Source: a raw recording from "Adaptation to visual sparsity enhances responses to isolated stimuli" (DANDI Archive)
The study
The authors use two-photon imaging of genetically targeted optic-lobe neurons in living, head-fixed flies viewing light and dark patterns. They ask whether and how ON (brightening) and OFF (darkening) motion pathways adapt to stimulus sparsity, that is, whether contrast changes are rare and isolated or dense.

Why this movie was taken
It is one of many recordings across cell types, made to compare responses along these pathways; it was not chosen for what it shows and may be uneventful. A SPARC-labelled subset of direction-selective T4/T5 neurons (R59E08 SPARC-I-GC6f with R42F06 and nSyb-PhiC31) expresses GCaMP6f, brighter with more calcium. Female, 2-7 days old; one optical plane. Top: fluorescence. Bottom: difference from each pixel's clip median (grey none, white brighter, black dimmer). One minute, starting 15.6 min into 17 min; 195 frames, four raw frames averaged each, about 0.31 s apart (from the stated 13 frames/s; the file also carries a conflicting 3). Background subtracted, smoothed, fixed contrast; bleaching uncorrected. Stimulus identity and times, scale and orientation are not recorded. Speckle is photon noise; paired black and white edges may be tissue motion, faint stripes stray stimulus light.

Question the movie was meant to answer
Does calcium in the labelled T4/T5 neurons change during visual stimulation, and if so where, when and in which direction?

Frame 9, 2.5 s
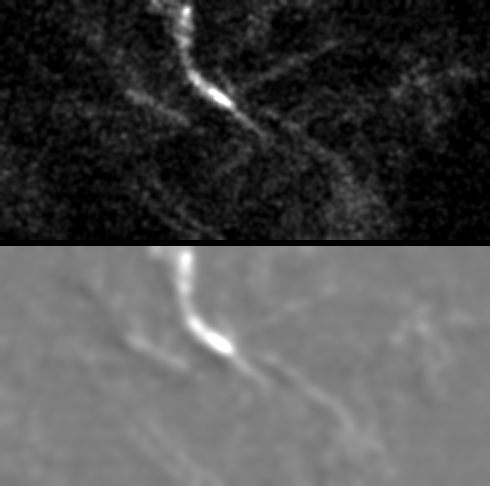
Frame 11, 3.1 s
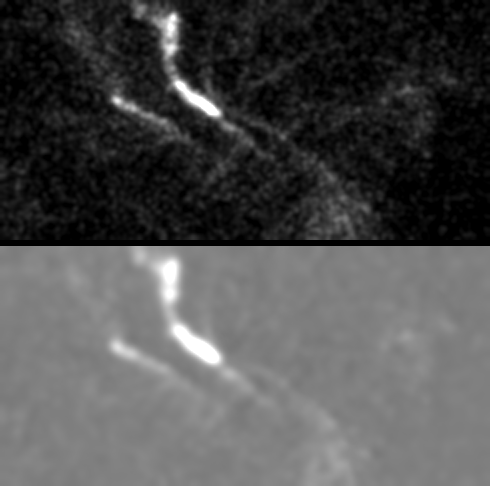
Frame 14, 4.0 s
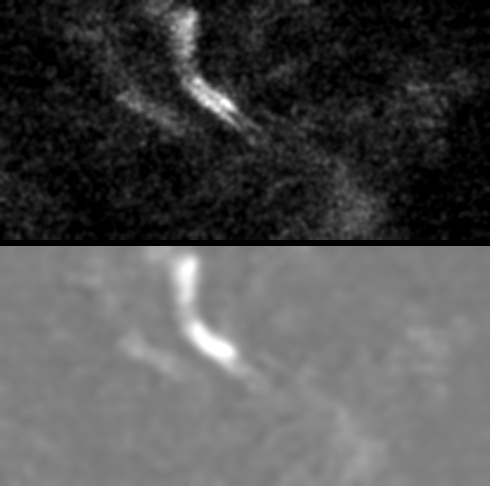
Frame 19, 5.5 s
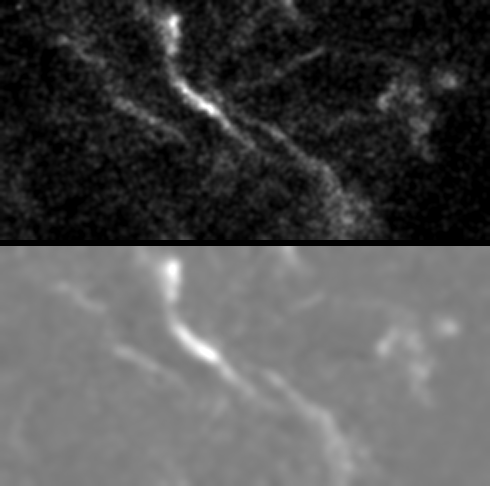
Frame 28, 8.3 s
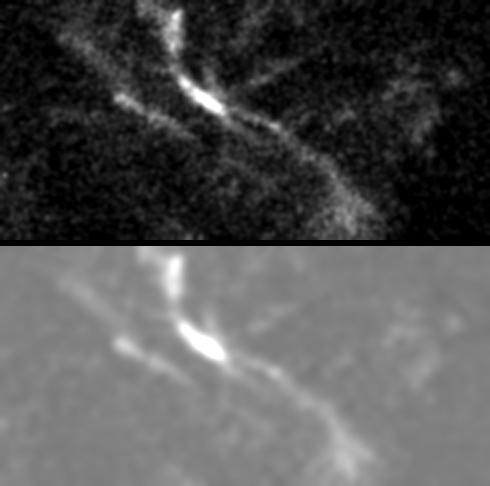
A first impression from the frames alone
Neighbouring T4/T5 neurites brighten in the same order in several episodes. Frames: the short process leads the bright neurite at 1.5 s then 2.2-3.1 s, at 6.8 s then 8.3 s, at 10.2 s then 11.1-11.4 s, and most cleanly at 31.7 s then 32.0-32.3 s, followed by the fainter neurite at 32.6 s. The notes treat the 31.7 s sequence and the early fluctuations separately; together they suggest a repeated order matching the neurites' side-by-side arrangement. Known: T4/T5 neurons are retinotopic, so an edge crossing adjacent receptive fields should activate neighbours in turn. Inference: the order reflects repeated motion in one direction. The lag varies from about 0.3 to 1.5 s, the early episodes overlap tissue movement, and at 0 and 3.1 s the order is not clear.

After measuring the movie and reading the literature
Fly motion neurons lit in turn once clearly
In a fly's visual brain, three neighbouring nerve fibres brightened one after another about a third of a second apart, once clearly and in five other cases only partly or with tissue movement in the way, probably because something moving crossed the patches of view they watch, which is expected of these cells.

What could not be tested comes first. There is no stimulus record, no raw-rate trace, and one minute of a 17-minute recording. Motion as the cause is therefore inferred. Within this movie, the test for a wider sweep across fibres came out against it: once sites on the same fibre were merged, 0 of 7 windows showed one (p 0.15-0.75).

T4 and T5 cells each watch a small patch of the visual world (established). A moving edge should light neighbours in turn. The first reader proposed that three adjacent neurites do so repeatedly.

One event is clear. At 31.7 s the short process rose first, the bright neurite 1.15 frames later (95% 1.11-1.19), and the fainter neurite 1.36 frames after that (1.11-1.66). The order holds without registration, at three thresholds and with clipping. The soma rises with the fainter neurite.

The repetition is partial. Short-process onsets are followed by the bright neurite within two frames in 6 of 7 cases, and never the reverse; the exception is another fibre. The fainter neurite completes the order in 2 of 6, and only 31.7 s is both complete and clean. The early onsets occur during tissue movement. There the one-frame lead (p 0.003) is not significant once movement and texture are regressed out (p 0.14), and these explain 41-66% of the two signals. Two of 8 bright-neurite onsets have no preceding short-process onset, including 56 s. From 13-31 s there is no lag. The three do not form a fixed chain.

A moving pattern remains the best reading of 31.7 s. In a second T4/T5 fly, 3 of 4 tested bursts run across the field, two right to left and one left to right, after merging. A third had too few events. That supports the general behaviour, not the cause here.

The last step carries its own rival: the fainter neurite runs to a soma beside the bright one, and may be the same cell. Against a fixed internal delay, bright neurite and soma vary together at zero lag at 0-13 s, and the soma region rises before the bright neurite at 54 s.

The source paper could not be read; its record does not mention this. Published work already uses the response timing of T4/T5 terminals to moving edges to separate cells. Averaging or clipping would not produce the 31.7 s order, but movement could produce much of the early flicker. The result is one clear, expected sequence with doubtful repeats.

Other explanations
1. Movement or defocus brings fibres into the plane in turn. About 55% as a main contributor to the frame-to-frame order at 0-13 s: proxies explain 41-66% of S and B and the lead loses significance; some onsets coincide with jumps. About 5% at 31.7 s: several-fold rises, little shift and the same order unregistered, although texture correlation is at the low end of quiet.
2. B and F/soma are one cell, so the B-to-F delay is within-cell calcium entry or filling. About 35%. For: F runs beside B to a soma and the two share timing at 31.7 s. Against: zero B-soma lag at 0-13 s, soma region rising before B and F at 54 s, a possible separate F branch (weak, z 4.8). Not resolvable in one plane.
3. Independent patches of a stochastic sparse stimulus. About 20% at 31.7 s, more for 0-13 s (inference).
4. Spontaneous activity. Under 5% (inference).

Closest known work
Nearest: PMC13211874 (opened, passages read). Calcium imaging of T4/T5 axon terminals; single-terminal ROIs are clustered from pixel position and the timing of the preferred-direction response to 20 deg/s edges. Same: neighbouring terminals respond at different times to a moving edge. Differs: a segmentation tool with a known stimulus, not individually visible neurites and soma. Left as new: nothing in kind; only this example.
PMC5582866 (opened, passages read): single T4/T5 cells with local receptive fields in columnar, retinotopic neuropils; predicts sequential responses. Differs: controlled local pulses to single cells.
PMC5047565 (opened, passages read): topographic maps of T4/T5 responses by direction; not the order of neighbours.
PMC8371135 (opened, passages read): local receptive fields of T5 inputs; background only.

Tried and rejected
First registration failed on an argument, was replaced and its search limit widened. Whole-clip S-B correlation at +1 frame (r 0.84 raw, 0.63 high-passed) is dominated by 0-13 s and one event, so not independent. Plane fits with unmerged maxima rejected: no main-movie sweep survives merging, and the Mi1 movie passes them. Neighbour-pair lag counts (3 of 146; 16 of 160; 17 of 187) too coarse. The 41 s and 54.5 s events are other fibres, not S. No paper on soma-neurite calcium timing in T4/T5 was found.
Could processing produce it? The movie is one plane, not a projection. Averaging four raw frames blurs each time to 0.31 s and cannot create a lag of one to two frames between whole fibres, but it hides order within a frame. The authors' motion correction and lateral jumps can create false flicker at 0-13 s. Display clipping and registration do not change the 31.7 s order. The one-minute excerpt limits the count and may favour a striking event.

